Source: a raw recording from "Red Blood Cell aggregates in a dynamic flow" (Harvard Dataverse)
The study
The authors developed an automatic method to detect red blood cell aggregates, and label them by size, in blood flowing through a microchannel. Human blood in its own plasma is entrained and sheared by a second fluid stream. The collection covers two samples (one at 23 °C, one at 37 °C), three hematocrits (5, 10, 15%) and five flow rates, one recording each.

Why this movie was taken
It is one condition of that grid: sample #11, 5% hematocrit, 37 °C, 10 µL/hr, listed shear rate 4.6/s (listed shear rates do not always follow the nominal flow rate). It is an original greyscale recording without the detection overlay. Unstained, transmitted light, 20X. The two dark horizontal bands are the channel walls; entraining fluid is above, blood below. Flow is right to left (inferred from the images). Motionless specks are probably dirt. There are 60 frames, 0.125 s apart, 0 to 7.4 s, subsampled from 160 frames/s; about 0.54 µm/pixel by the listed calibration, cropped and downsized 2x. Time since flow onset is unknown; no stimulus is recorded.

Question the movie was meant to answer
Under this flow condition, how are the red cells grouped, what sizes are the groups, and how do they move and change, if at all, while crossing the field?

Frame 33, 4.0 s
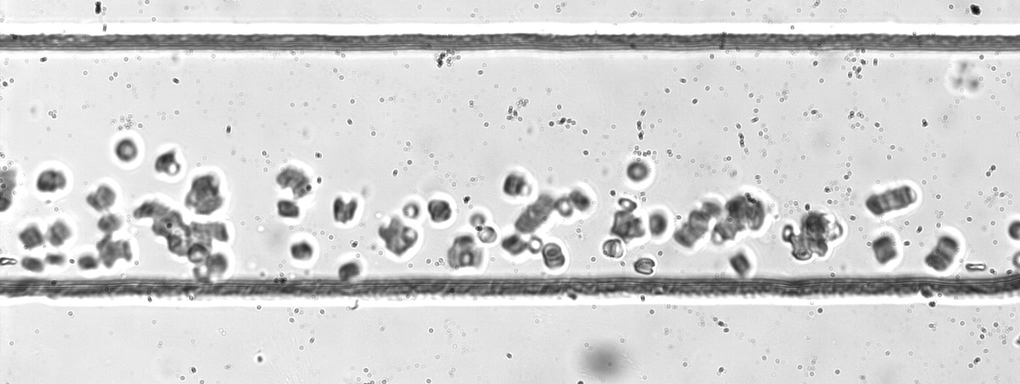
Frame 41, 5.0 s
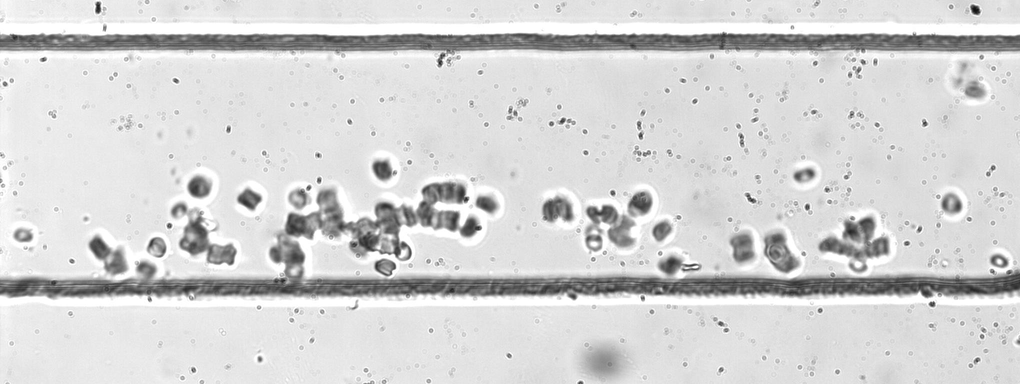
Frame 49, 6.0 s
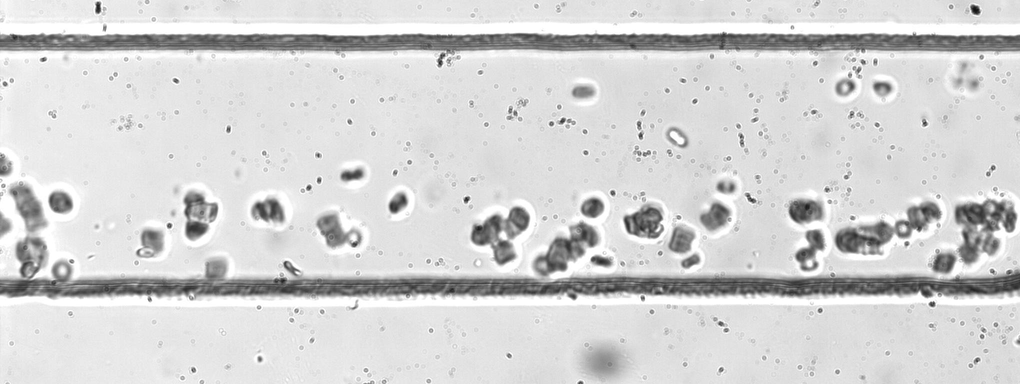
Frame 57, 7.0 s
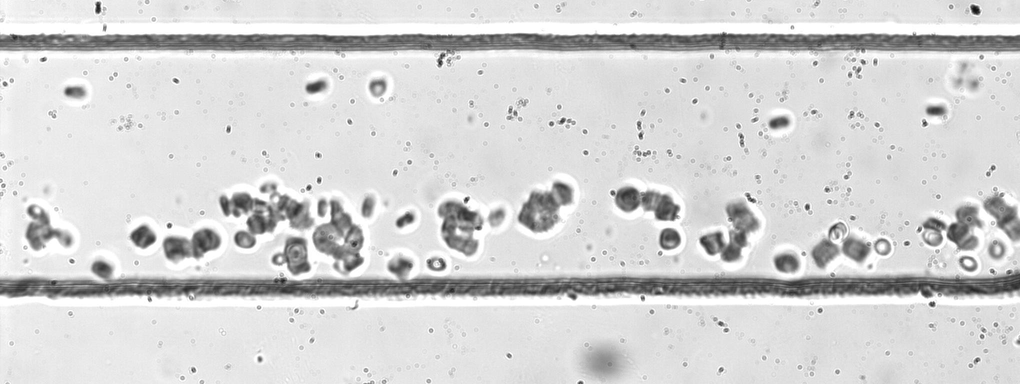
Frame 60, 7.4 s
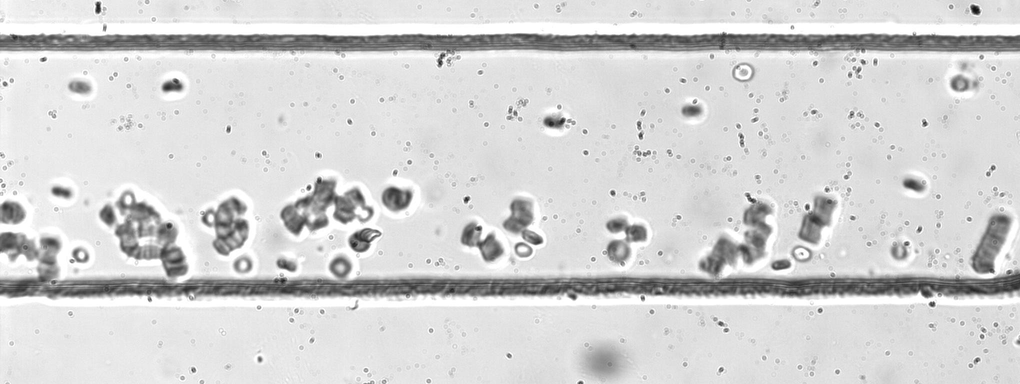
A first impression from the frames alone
Two stray red cells close in, nearly touch, then separate without passing, as if they had swapped streamlines. By eye from the sheets, the centre-to-centre gap shrinks from about 23 µm (5.9 s) to about 13 µm (6.3-6.5 s), then grows to about 25 µm (6.9 s) and 45 µm (7.4 s). The follower is the faster cell before the encounter and the slower one after it, although both stay at about the same distance from the side wall and neither overtakes. Two independent cells at fixed depths would keep one sign of relative velocity. Inference: the near-contact shifted the cells in depth, a reversing or swapping encounter of the kind known for particle pairs in confined shear. Because the cells do not stick, it also gives a view of red-cell collision outside plasma. Tumbling-dependent drift of one cell is an alternative.

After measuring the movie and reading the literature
Two red cells meet, trade speeds, then part
In one clear case, two single red blood cells drifting in line beside the blood came close, exchanged their speeds relative to the flow and moved apart without passing or sticking; a small shift of each cell up or down in the channel is the likely cause but was not seen.

Three tests that would settle the cause fell short. Focus showed no depth change, though it probably could not see one so small. No other movie gave a clear repeat. The full-rate recording was not available. What follows is one clear event among seven close encounters that I could follow from approach to departure.

Some red cells stray from the blood into the entraining stream, which a sister paper from the same group says is phosphate-buffered saline. Late in this movie two of them travel in line about 20 µm from the side wall. Their projected separation falls from 28.5 to 14.4 µm and then grows to 50 µm. They are distinct in every frame, and at closest approach they move relative to each other by less than 4 pixels per frame across a 27-pixel gap, so they were not confused and did not slip past each other.

The first reader missed that the flow itself is speeding up. Divided by the speed of a third cell well ahead, the leader goes from 5% slower to 11% faster, and the follower from 11% faster to 6% slower, while their mean stays within 3%. They traded relative speeds. Against a second reference cell the late values drift by about 6%, so the exchange is not perfectly tidy. Distant pairs drift by up to 0.144, against 0.257 here.

The best reading is that each cell was pushed slightly up or down, into faster or slower fluid. In-focus cells run about twice as fast, and the leader's small sideways shift has the wrong sign. With an assumed mid-depth focus, 1-2 µm would do. This is inference. Tumbling explains little once the smooth trend is removed, although the follower's raw speed does correlate with its apparent shape. Independent drift is the main remaining rival, since one weak pair at 5 µL/hr also changed sign once far from contact.

Of the seven encounters, three reversed (this one clearly, one weakly at each of 5 and 7.5 µL/hr) and four were overtakes. The tally was made by eye. Movies at 20 and 35 µL/hr could not be used.

The linked paper could not be opened; the record and sister paper do not describe such pairs. The nearest paper opened, PMC2631282, reports velocity fluctuations statistically. Swapping pairs of spheres are known to me only from memory. This is a good single example of a probably known kind of encounter.

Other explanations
1. Tumbling sets each cell's speed. After removing the smooth trend, speed correlates weakly with apparent aspect ratio (r=0.32 leader, 0.24 follower; n=10 steps; residual SD 0.009-0.014, against a change of 0.17-0.18). For it: the follower's raw speed correlates with aspect ratio at r=-0.61, though the leader's does not (0.02). The reference cell keeps a bar-like view throughout, so it is no control for tumbling. About 10%.
2. Independent slow height drift crossing zero. For: far pairs swing up to 0.144, the 5 µL/hr pair changes sign once far from contact, and flow rate was changing. Against: size, opposite sign in the two cells, timing. About 12%.
3. In-plane lateral swap as the whole cause. One neighbour (y=110) runs 8-11% faster than the pair mean and another (y=122) 2% slower to 5% faster, but their depths are unknown, so this is no clean gradient. The lateral offset changes by only 1-2 px and the leader's shift has the wrong sign. About 5%.
4. Artefact (identity error, unseen passing, pump acceleration alone). Excluded by gap and by the ratio to a reference; about 1%.
The remainder is unexplained.

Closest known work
Nearest opened: PMC2631282 (passages). Same: hydrodynamic interactions between flowing red cells change individual velocities. Different: dense blood in a shallow channel, statistics only; the passages read show no isolated pair. Left over as possibly new: a tracked red-cell pair exchanging relative speeds without passing.
PMC6053157 (opened, passages): same group and two-fluid method; collisions treated only as promoting aggregation.
PMC9606212 (opened, passages): simulated red cells and platelets; collisions modelled as repulsion; no swapping in the passages read.
PMC5555679 (opened): repulsion of spheroidal particles from rough walls; no match for pair or swap terms.
From memory, not opened: wall-induced swapping trajectories of spheres in confined shear (Zurita-Gotor and co-workers, J Fluid Mech, about 2007) and vesicle and capsule pair studies, the same kind of event. Searches 6, 7, 17, 24, 25, 27, 28 and 32 did not return them.

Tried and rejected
Identity swap or unseen passing (rejected by gap). Pump acceleration as cause (real, cancelled by a reference cell). Focus as depth readout (no change found, sensitivity unproven). Tumbling regression (weak). In-plane gradient (neighbour depths unknown; wrong sign for leader).
Projection and excerpting: the plan view hides depth, so the 14 µm minimum is a projected distance and true separation may be larger; projection cannot make in-line cells reverse their relative motion along x. Authors' subsampling to 8 frames/s leaves the exact moment and any contact unresolved, but motion of 3.7 px/frame or less rules out aliasing of identity. The 2x downsizing cannot produce a 66 px gap change. No averaging was used except a median background. Tracks come from one stretch ending with the file, so later behaviour is unknown.

